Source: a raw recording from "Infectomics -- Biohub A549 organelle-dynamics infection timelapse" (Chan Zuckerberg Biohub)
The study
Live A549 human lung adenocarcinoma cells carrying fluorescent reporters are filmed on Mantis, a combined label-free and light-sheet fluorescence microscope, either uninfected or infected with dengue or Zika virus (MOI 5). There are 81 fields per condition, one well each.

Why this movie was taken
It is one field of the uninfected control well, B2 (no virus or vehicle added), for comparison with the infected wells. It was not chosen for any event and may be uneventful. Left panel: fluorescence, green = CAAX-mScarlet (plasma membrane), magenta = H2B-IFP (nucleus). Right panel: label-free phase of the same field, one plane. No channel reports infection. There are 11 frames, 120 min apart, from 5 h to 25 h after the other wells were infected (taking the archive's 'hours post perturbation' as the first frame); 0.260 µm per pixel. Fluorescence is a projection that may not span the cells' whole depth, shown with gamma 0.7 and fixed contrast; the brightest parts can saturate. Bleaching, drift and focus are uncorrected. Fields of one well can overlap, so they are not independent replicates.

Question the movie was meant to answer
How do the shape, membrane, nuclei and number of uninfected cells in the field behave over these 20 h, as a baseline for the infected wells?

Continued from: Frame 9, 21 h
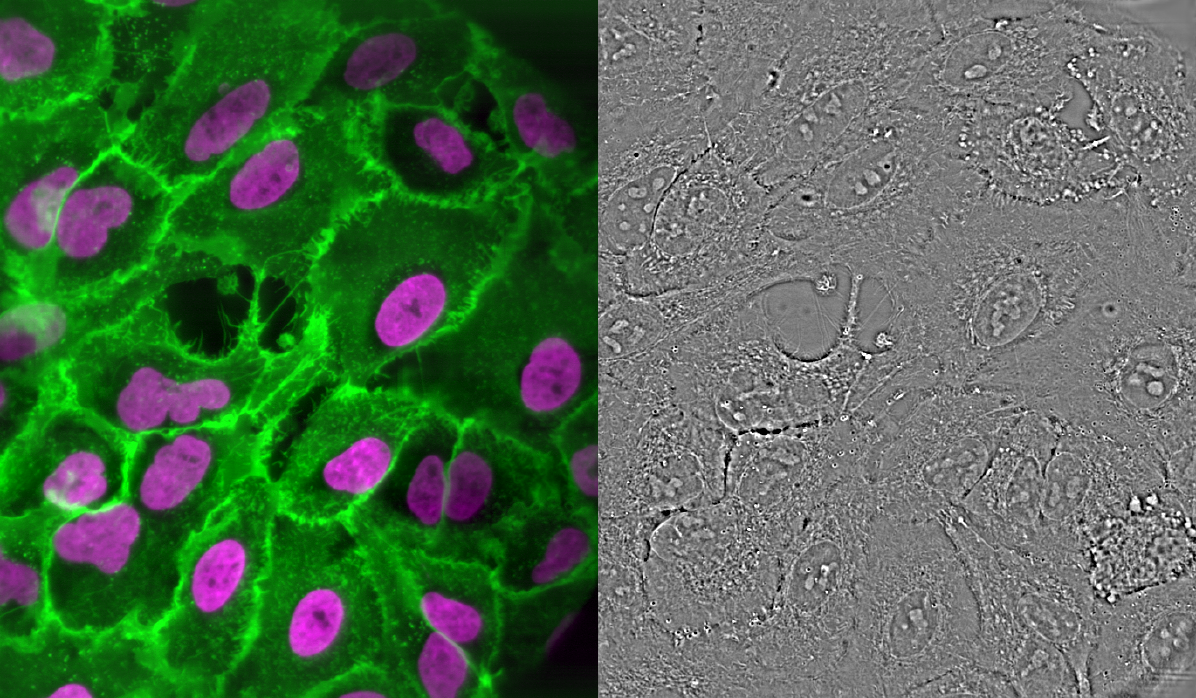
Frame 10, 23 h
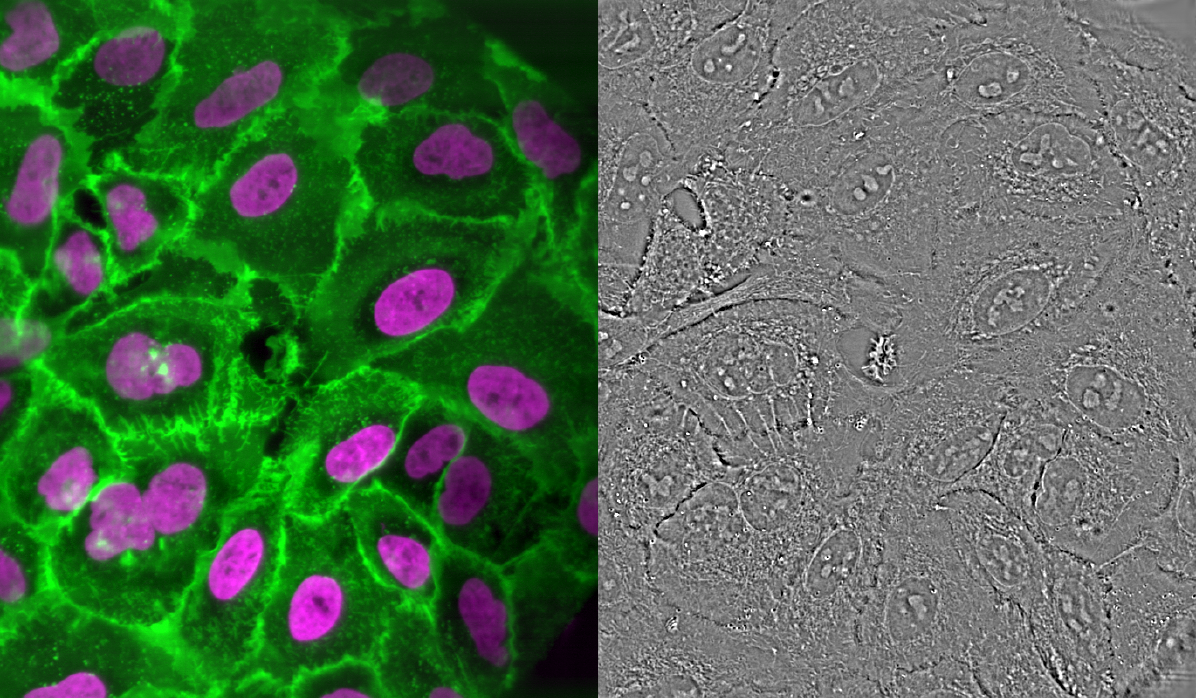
The sheet has largely repaired its tear. The cluster's upper cell has respread, reducing the opening to a small hole beside a remaining CAAX-rich clump, probably debris or a ruffle. Its taut lower border is now a comb of fine projections, probably filopodia or retraction fibres across overlapping cells. Its nucleus has shortened into two broad lobes, again suggesting changing load. Bright CAAX spots lie over the cleft, perhaps internal membrane or surface folds.

At upper left, two smaller nuclei in granular cells flank a small hole where one larger, notched nucleus lay. That cell probably divided and is respreading, though migration is possible.

The upper-right pair has closed its gap into a shared border, and both nuclei have enlarged, from about 145 to 210 µm², as expected when daughters respread and their chromatin decondenses; this supports the proposed division. At lower right, the granular cell has given way to flat membrane and intact nuclei without H2B fragments. Respreading is the simplest reading, though migration or detachment remains possible and death is unproven.

Two lower cluster nuclei now touch or overlap without a clear CAAX border. They belonged to cells with a visible border between them at 19 h, so overlap of neighbours is likelier than failed cytokinesis; fusion is possible but unproven.

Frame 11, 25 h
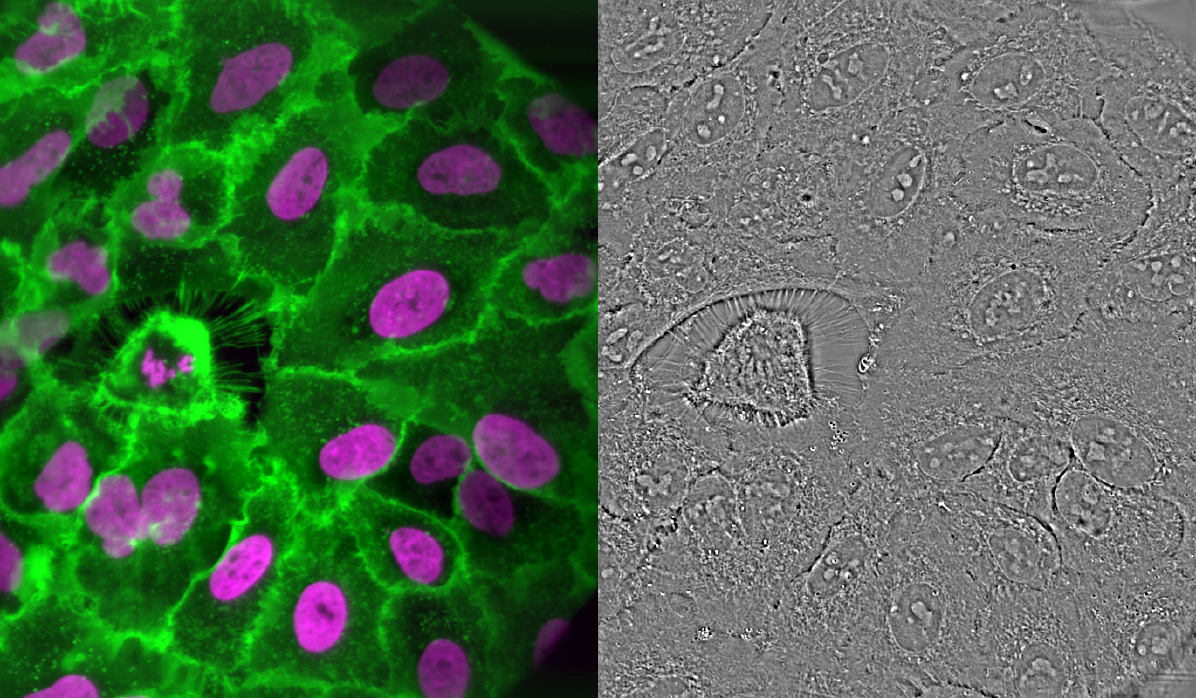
The cluster's upper cell has entered mitosis, so its deeply lobed nucleus did not stop it from cycling. H2B has condensed into bright, irregular clumps in two unequal groups, and the cell has pulled in from its neighbours. A fan of CAAX-positive retraction fibres still anchors it to its former outline. Mitotic rounding normally comes from RhoA-driven cortical contraction and adhesion loss (PMC3763371, PMC9106588). The uneven chromosomes fit prometaphase, or faulty alignment expected in an aneuploid cell; one frame cannot separate these. Apoptosis is less likely, since the clumps are chromosome-like and the fibres orderly. The cell with clumped H2B at 5 h looked much the same and was followed by two decondensed nuclei.

Elsewhere the sheet stays nearly closed. The upper-left hole has sealed, and both flanking nuclei are more lobed, so if they are sisters, lobing arises soon after division. Nearby, a neighbour's jagged lamella overlies a nucleus, showing that these cells overlap. The touching lower cluster nuclei remain unresolved. No death is clear.

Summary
Uninfected A549 cells build an epithelial sheet by migrating, dividing and respreading. At 5 h they were subconfluent, with one pair finishing division and two other rounded cells, one carrying clumped H2B. By 7 h the pair had flattened and re-formed interphase nuclei. The clumped cell had given way to two nuclei joined through a narrow neck by H2B signal, probably a chromatin bridge after an abnormal mitosis. From 9 to 15 h, cells repeatedly extended and withdrew lamellae, broke and remade contacts, and left membrane strands that were probably retraction fibres. Spreading closed gaps steadily: cell-free space fell from roughly a fifth to a quarter of the field at 5 h to a few per cent by 15 h and about 1% by 19 h. The sheet reopened above the lobed-nucleus cluster at 21 h and had largely repaired by 23 h, probably through the balance of actin-driven protrusion and actomyosin contraction. Nuclear pairs replaced single nuclei above the centre (7 h), at upper right (21 h) and upper left (23 h), suggesting divisions between frames; rounded bodies at lower right (17 h) were followed by a matched pair of nuclei (19 h). By 25 h the cluster's upper cell had pulled in with condensed, uneven chromosomes, anchored by retraction fibres. Refractile bodies with little H2B (9 and 11 h) were probably dead-cell remnants, but no death was seen happening.

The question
The movie answers this partly. The baseline is spreading, ruffling cells that close gaps, with CAAX-rich borders that keep remodelling and nuclei that range from smooth ovals to persistently lobed forms whose outlines change between frames. Rounding occurs without virus, through mitosis (5 and 25 h) and in granular cells (17 and 21 h) that more likely divided or respread than died. Visible nuclei rise from about 20 at 5 h to nearly 30 at 25 h, a rough count including edge cells. Division contributes, but migration and drift prevent a growth rate. Two-hour sampling misses most mitoses and could miss deaths, and reporter brightness is not reliable with uncorrected bleaching and focus, H2B saturation in the first frames and fading toward the right-hand corners. One field cannot represent the well.

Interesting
1. A cell in the cluster kept a lobed nucleus through most of the movie and then entered mitosis with uneven chromosome groups. Lobing may reflect aneuploidy, altered lamins or mechanical load. Mitotic entry is likely; missegregation is a guess. Imaging every 3–5 min, chromosome FISH and lamin staining would test this.

2. The 5 h dividing pair became the two nuclei pressed against a shared border from 9 to 21 h, still neighbours at 25 h; their positions and sizes can be followed from frame to frame. Sister cells may stay attached long after division, through junctions or a slow-resolving bridge. Lineage tracking with E-cadherin and midbody markers would help.

3. Two lower cluster nuclei touch without a clear CAAX border at 23 and 25 h. They belonged to cells separated by a border up to 19 h, so failed cytokinesis does not explain them; overlapping cells are likeliest, fusion less so. Full-depth stacks and photoactivating a cytosolic marker in one cell would show whether they share cytoplasm.

4. The probable chromatin bridge at 7 h was followed by a dim H2B body against one nucleus (9 h) and two nuclei pressed together (11 h). Chromatin trapped in the bridge can delay abscission or lead to furrow regression (PMC8699595); which happened here is unknown. Faster imaging with a midbody marker would show it.

